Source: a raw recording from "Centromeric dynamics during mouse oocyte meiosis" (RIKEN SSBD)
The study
Confocal time-lapses of mouse oocytes in meiosis, on SUMO, PIAS ligases, Sgo2 and PP2A at centromeres, and on centromeric cohesion.

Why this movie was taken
The file name suggests it belongs to a set recording where PIAS1 localizes; the collection has other oocytes with PIAS1, PIAS3 or PIAS4. One oocyte expresses mEGFP-PIAS1; no other treatment is stated. Left: fluorescence, a maximum projection of 17 planes 1.5 µm apart, so depth is lost and overlying signals merge. Green is mEGFP-PIAS1; magenta is unnamed, probably H2B-mCherry (chromosomes). Right: transmitted light, middle plane only. 0.128 µm per pixel; each panel is 33 µm wide, so only part of the oocyte is in view. 216 frames, about 3.01 min apart, 0 to 647 min; the stage at the first frame is not recorded. 128 frames are missing and appear black, so events can fall in gaps and the last usable image may precede 647 min. Whole-field jumps are probably the microscope re-centring on the chromosomes. Images are smoothed, gamma 0.8, with one fixed contrast per channel; a weak channel may show mostly background. Bleaching is uncorrected.

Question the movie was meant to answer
Where is PIAS1 in the oocyte relative to the chromosomes, and does its distribution or level change during meiosis?

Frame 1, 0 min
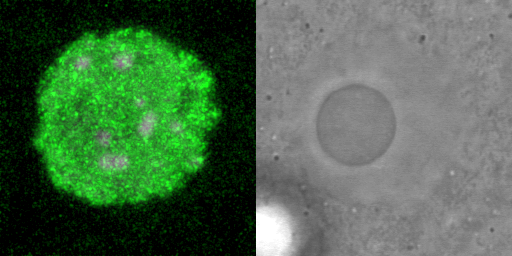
This is a mouse oocyte, probably at or near full size, still in prophase I arrest, with its large nucleus, the germinal vesicle, intact. In transmitted light the germinal vesicle is a smooth zone clear of cytoplasmic granules, holding one compact nucleolus about 10 µm wide. PIAS1, a SUMO E3 ligase that helps attach SUMO to target proteins, fills this nucleus, about 23 µm across, and stops sharply at its border; the cytoplasm is near background. The nuclear envelope is therefore still a working barrier, and PIAS1 is probably held inside by import and binding.

The chromatin signal (probably H2B-mCherry) also fills the nucleus, as expected for dispersed chromatin, although some may be unbound histone. Its few bright patches are probably chromocentres, blocks of heterochromatin. Some project at the rim of the nucleolus but no closed ring surrounds it. In other mouse oocytes chromatin gathers into such a ring as transcription shuts down [PMC10380668], so this nucleus looks incompletely converted. PIAS1 is grainy and somewhat stronger in patches at the nuclear periphery, and is no stronger on the chromocentres than beside them. The projection cannot show whether PIAS1 enters the nucleolus.

In oocytes generally, resumption of meiosis brings Cdk1 activation, envelope breakdown, condensation of bivalents, spindle assembly and, hours later, anaphase I with polar body extrusion. Centromeric cohesin, protected by Sgo2–PP2A, must survive that division. The movie asks whether PIAS1, once released from the nucleus, disperses, is lost, or gathers on chromosomes or centromeres, where it could direct SUMO modification.

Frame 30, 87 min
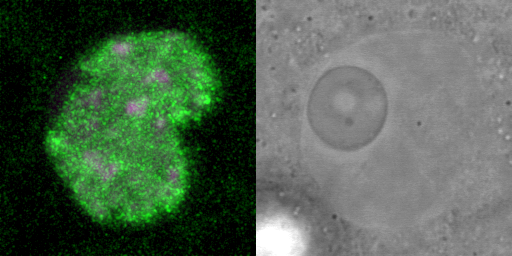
The germinal vesicle is still closed but badly deformed: shallow notches come and go before 54 min, when it is again round, and between 66 and 87 min PIAS1's outline becomes kidney-shaped, with a deep indentation opposite the nucleolus. PIAS1 still ends sharply and the cytoplasm stays near background, so the envelope probably remains a barrier. In other mouse oocytes, cytoskeletal forces and envelope folding distort the nucleus before breakdown, which may be approaching here; a pre-existing fold rotated into view is also possible. The middle transmitted plane shows no clearly matching notch.

The nucleolus now lies against the nuclear border and contains vacuole-like inclusions. The part of it nearest the border holds almost no PIAS1, only a faint haze in the chromatin channel. This suggests PIAS1 is largely excluded from the nucleolus, a point the first frame left open.

Nuclear PIAS1 had already dimmed by about a sixth by 57 min without visible cytoplasmic gain, so bleaching or turnover fits better than bulk leakage. The histone signal rises over the same time, so a general loss of focus is unlikely. The chromocentres stay separate, and PIAS1 is not enriched on them.

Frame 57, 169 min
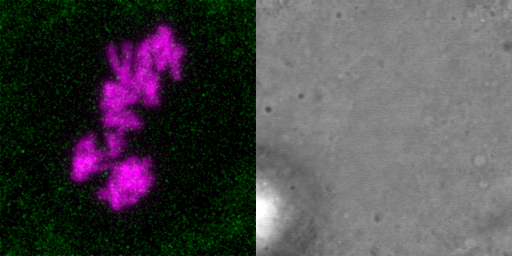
Germinal vesicle breakdown falls in the gap between 108 and 138 min, and by 169 min the oocyte is in early meiosis I, probably prometaphase. At 108 min the nucleus is ragged and indented but still holds PIAS1; by 138 min its border and nucleolus are gone, and the dispersed chromatin has condensed into a knobbly, crowded mass. By 169 min rod-like arms, probably bivalents, stand out along an irregular band about 24 µm long, with two clumps at one end. They are not aligned on a plate; microtubules, unlabelled here, are probably starting to sort them. The brighter chromatin signal fits compaction, perhaps with continued H2B synthesis.

Most PIAS1 has left, but a remnant stays on the condensing chromosomes: at 138 min it traces their shape at about twice the level just beside them. This excess falls by more than half by 141 min and to about a sixth by 150 min, while the histone signal brightens, so bleed-through cannot explain it. PIAS1 therefore appears to bind chromatin briefly and then come off, perhaps as condensation or Cdk1 activity rises. No separate centromeric dots are resolved.

The cytoplasm, meanwhile, becomes brighter than before breakdown, so PIAS1 at least partly disperses. Spreading through a typical oocyte would dilute it roughly 30- to 40-fold, though some degradation remains possible. By 169 min the haze is lower around the chromosomes than farther out.

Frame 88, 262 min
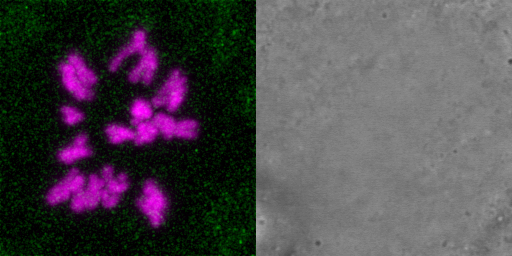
The oocyte is still in prometaphase I, roughly 2 to 3 h after envelope breakdown, and its bivalents are being pulled apart from one another without yet lining up. Most of the spreading happens by 217 min, when the crowded band has opened into separate bodies. Slower sorting follows: the central cluster stretches into a row, and the link between two neighbouring groups is broken by 247 min. The chromosomes now cover about 20 by 26 µm around open gaps, with no plate. In other mouse oocytes, growing acentrosomal spindles push chromosomes outward and attachments are corrected over hours. That probably acts here, although the spindle is unlabelled and a change in viewing angle could add to the spread.

PIAS1 does not follow the separated chromosomes. Its faint haze remains lowest among them and slightly stronger outside, consistent with weak exclusion from a spindle region. Scattered specks on and between chromosomes do not persist, so no centromeric pool is detectable.

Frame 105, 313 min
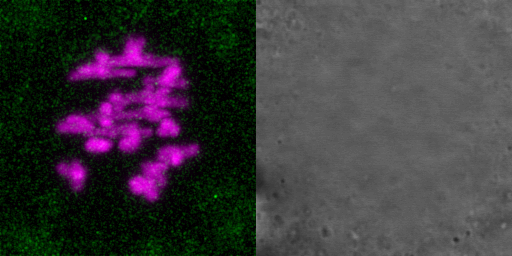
The oocyte is still in prometaphase I, but its bivalents are now coming under tension along a shared axis. At 262 min they were mostly compact and pointed in different directions. By 289 min some are drawn into thin rods, and by 304–313 min many lie roughly parallel, the longest spanning about 8–9 µm, though overlap or movement between planes could exaggerate this. Microtubules are probably pulling homologous kinetochores toward opposite poles while chiasmata and arm cohesion resist, which would place the unlabelled spindle along that axis. The whole set also gathers inward, from about 26 to 22 µm across the axis, and the central gaps narrow. Several bivalents remain scattered and there is still no plate.

PIAS1 does not respond to this change: its haze stays weakest among the chromosomes, and specks on or beside them are not sustained. The surrounding cytoplasm is granule-free in transmitted light, consistent with a spindle region that excludes organelles and, weakly, PIAS1.

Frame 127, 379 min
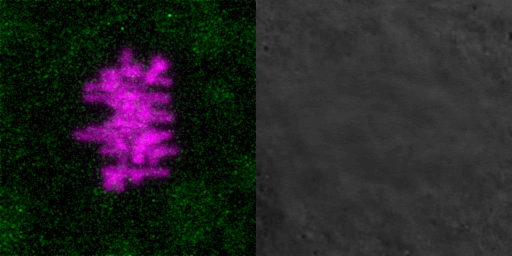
The bivalents congress during this interval, bringing the oocyte to late prometaphase or early metaphase I, roughly 4 to 5 h after envelope breakdown. At 325 min they still form three groups with open gaps between them. By 358 min the gaps have largely closed, and by 379 min the chromosomes form a broad, ragged plate, with the set's extent along the presumed spindle axis reduced from about 19 to 14 µm. Most are now parallel rods crossing the plate, which strengthens the earlier reading of homologues pulled toward opposite poles while still joined. Motors and balanced kinetochore pulling probably move them to the equator. A few ends still protrude, and no homologues have separated, so arm cohesion apparently holds.

PIAS1 does not join the aligning chromosomes: a speck on them at 358 min is gone by 379 min. Its haze remains low around the plate and stronger farther out, perhaps slightly more visibly than before, still consistent with weak spindle exclusion.

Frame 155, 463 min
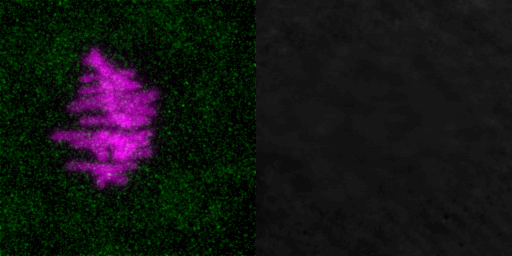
The oocyte is holding metaphase I, roughly 5.5 to 6 h after envelope breakdown, while its bivalents stay stretched between the presumed poles. The chromosome set keeps almost the same size, about 14 µm along that axis and 18 µm across, but the compact, obliquely turned bodies seen at its margin at 379 min are mostly replaced by parallel rods. Homologous kinetochores are therefore probably more uniformly bi-oriented, with cohesin beyond chiasmata resisting the pull. One bivalent at the end of the plate still lies obliquely, and some tips reach well out. No two sets have separated, so anaphase has not begun; in other oocytes, the spindle checkpoint and APC/C timing set this delay.

PIAS1 still does not outline the chromosomes, and one bright speck on them is not evidence of a centromeric pool. Its haze next to the plate has brightened somewhat since 379 min, so the contrast around the chromosomes is weaker. It remains lower toward both presumed poles than beside the two ends of the plate, which still fits weak exclusion from a spindle region. New PIAS1 synthesis could raise the haze, although changed depth or overlying cytoplasm could also do so.

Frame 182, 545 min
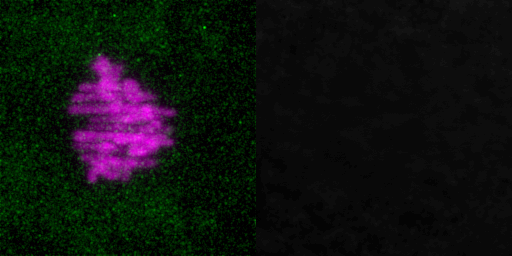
The oocyte is still held in metaphase I, now roughly 7 h after envelope breakdown, with its bivalents under tension but not released. The chromosome set keeps its length of about 14 µm along the presumed spindle axis and narrows only slightly across it, from about 18 to 17 µm. Within that steady outline, individual bivalents keep shifting: the long tip seen at 463 min is gone by 475 min, and another reaches out on the opposite side at 518–530 min, then becomes less prominent. This probably reflects small kinetochore–microtubule adjustments, although rotation could contribute. No central gap opens, so homologues have not segregated and arm cohesion apparently still holds, probably because APC/C has not yet activated separase enough.

PIAS1 remains a dim haze, but it keeps brightening around the plate and now has a clear shape: it is about twice as strong beside the two ends of the plate as toward either presumed pole. That pattern fits weak exclusion from a spindle lying along the axis, although the dimmer pole may also face thinner cytoplasm as the oocyte's edge comes nearer. Continued synthesis could account for the rise, or a change in depth. Fine grain overlies the chromosomes, but without stable paired foci it does not demonstrate centromeric PIAS1.

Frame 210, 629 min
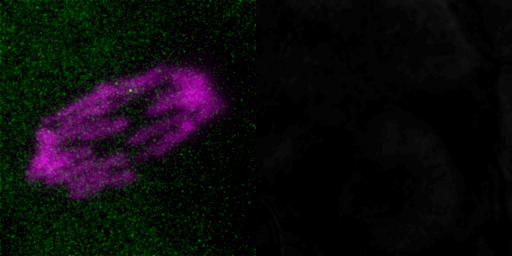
The oocyte enters anaphase I between 563 and 578 min, roughly 7 to 8 h after envelope breakdown. The plate is still intact at 563 min; by 578 min the homologues are moving apart and the set spans about 23 µm along the spindle axis. By 602 min dense chromatin lies at both poles with long arms trailing inward, as expected when kinetochores of near-telocentric mouse chromosomes lead. APC/C has probably activated separase to cleave arm cohesin.

Release looks uneven and slow. Several strands still span the middle, and compact bodies lag there; one, at an edge of the spindle, persists from 578 to 614 min. It sits at the end of the former plate where a bivalent had lain obliquely through metaphase, so that pair may be the laggard, although it cannot be followed through the gap. By 629 min most strands have parted, but one edge still appears bridged, although projection could overlap separate arms. The whole set reaches about 27 µm, probably through spindle elongation. Persistent cohesion or DNA entanglement could hold these arms; without a control lacking PIAS1, its expression cannot be blamed.

PIAS1 marks neither the leading, centromere-rich ends nor the space between the sets; one bright speck beside the strands at 629 min is isolated. Its haze fades beyond one set, where a faint transmitted-light contour suggests nearby cortex. Polar body extrusion is not clearly visible.

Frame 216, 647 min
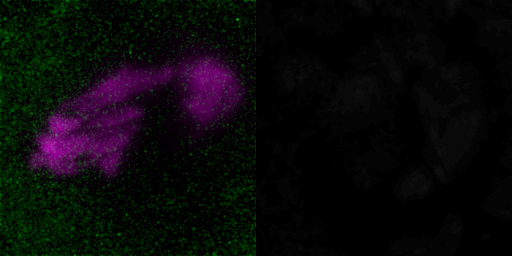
The oocyte completes most of its homologue separation here, reaching late anaphase or early telophase I more than an hour after anaphase began. At 632 min arms still trail from both sets. By 647 min the set nearer the presumed cortex has become a rounded mass about 8 µm wide, and a gap of roughly 5 µm separates most chromatin. Its arms have probably been drawn in toward the pole, although an end-on turn could also hide them, and its dimness and blur could reflect movement out of the imaged depth. The other set keeps long arms, and one edge strand almost reaches the compact mass, so a late bridge may persist.

Faint oblique contours in transmitted light run near the gap. They could mark a forming polar body boundary, but one dim plane cannot establish extrusion.

PIAS1 remains a weak haze, lowest around the gap and outer set. The 629-min speck is gone by 632 min, and no chromosomal or centromeric pool appears. Overall, PIAS1 is nuclear before breakdown, stays briefly on the condensing chromosomes just after it, and is then a diffuse haze up to this point, though weak binding could remain undetected.

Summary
The oocyte begins in prophase I arrest, with mEGFP-PIAS1 confined to an intact germinal vesicle whose chromatin is dispersed, with a few chromocentres. The nucleus deforms by 87 min and breaks down between 108 and 138 min. A remnant of PIAS1 stays on the condensing chromosomes at 138–144 min and is almost gone by 150 min, leaving a faint haze. The bivalents spread apart (to 262 min), stretch along a shared axis (about 289–313 min) and congress into a ragged plate by 379 min. They stay stretched in metaphase I through 563 min, presumably because spindle pulling on homologous kinetochores is balanced by cohesin beyond the chiasmata. Anaphase I begins between 563 and 578 min, probably when APC/C activates separase. Arms trail and some chromatin lags at 578–629 min. By 647 min most homologues form two sets, though a late bridge may persist. Polar body extrusion is not established, and the spindle, cohesin and separase are inferred, not labelled.

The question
The movie answers partly. PIAS1 is nuclear before breakdown, grainy and not concentrated on chromocentres (0–87 min). Just after breakdown it is about twice as strong on the chromosomes as beside them (138 min), then leaves within about 10 min. From then on it is diffuse, usually lowest near the chromosomes or toward the presumed poles, with no stable chromosomal or centromeric pool through anaphase. Its local level falls sharply at breakdown while the cytoplasm brightens, so dispersal and dilution explain at least part of the fall; bleaching and degradation are not excluded. The haze beside the plate then rises (379 to 563 min), perhaps by new synthesis, though imaging depth could contribute. This oocyte should not be read as showing that PIAS1 never reaches centromeres. In two other oocytes of the same set, bright PIAS1 foci later appear on the chromosomes, in one of them on the chromosomes retained after the polar body forms, at about 530 min. The present movie ends before that stage. Without a centromere label, even those foci are only probably centromeric.

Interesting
1. Homologues separate unevenly and slowly. Strands and compact bodies lag from 578 min, and one edge may still be bridged at 647 min, about 70–85 min after onset. Another oocyte expressing the same fusion had two clean sets within about 12 min of an intact plate, so tagged PIAS1 alone does not cause this. Residual arm cohesion, DNA entanglement, long poorly compacted arms or merotelic attachment could. Lagging is fairly certain, a true bridge is not. Test with full three-dimensional stacks, Rec8, condensin and kinetochore labels, and oocytes without PIAS1 expression.

2. PIAS1 stays briefly on chromosomes after envelope breakdown (138–144 min). Its match to chromosome shape and its loss while the histone signal brightens argue against bleed-through, and another oocyte of the set shows the same, more strongly. Cdk1 phosphorylation or condensation could release it. Confidence in the event is good, in the cause low. Test with frequent imaging through breakdown, Cdk1 inhibition and PIAS1 mutants unable to bind DNA or SUMO.

3. PIAS1 is weakly reduced around the chromosomes through much of meiosis I; at 545 min it is about half as strong toward the presumed poles as beside the plate's ends. The spindle or its organelle-poor surroundings may exclude it, but nearby cortex and depth could contribute. Confidence is moderate. Test with a tubulin label, free mEGFP as a control, and nocodazole.

4. The germinal vesicle becomes indented, and nuclear PIAS1 dims, before breakdown (57–108 min). Cytoskeletal forces could fold the envelope; bleaching, turnover or slow export could lower PIAS1. The shape change is fairly certain, unless an older fold rotated into view; the causes are not. Test with a lamina label, actin or microtubule inhibitors, and photobleaching controls in arrested oocytes.

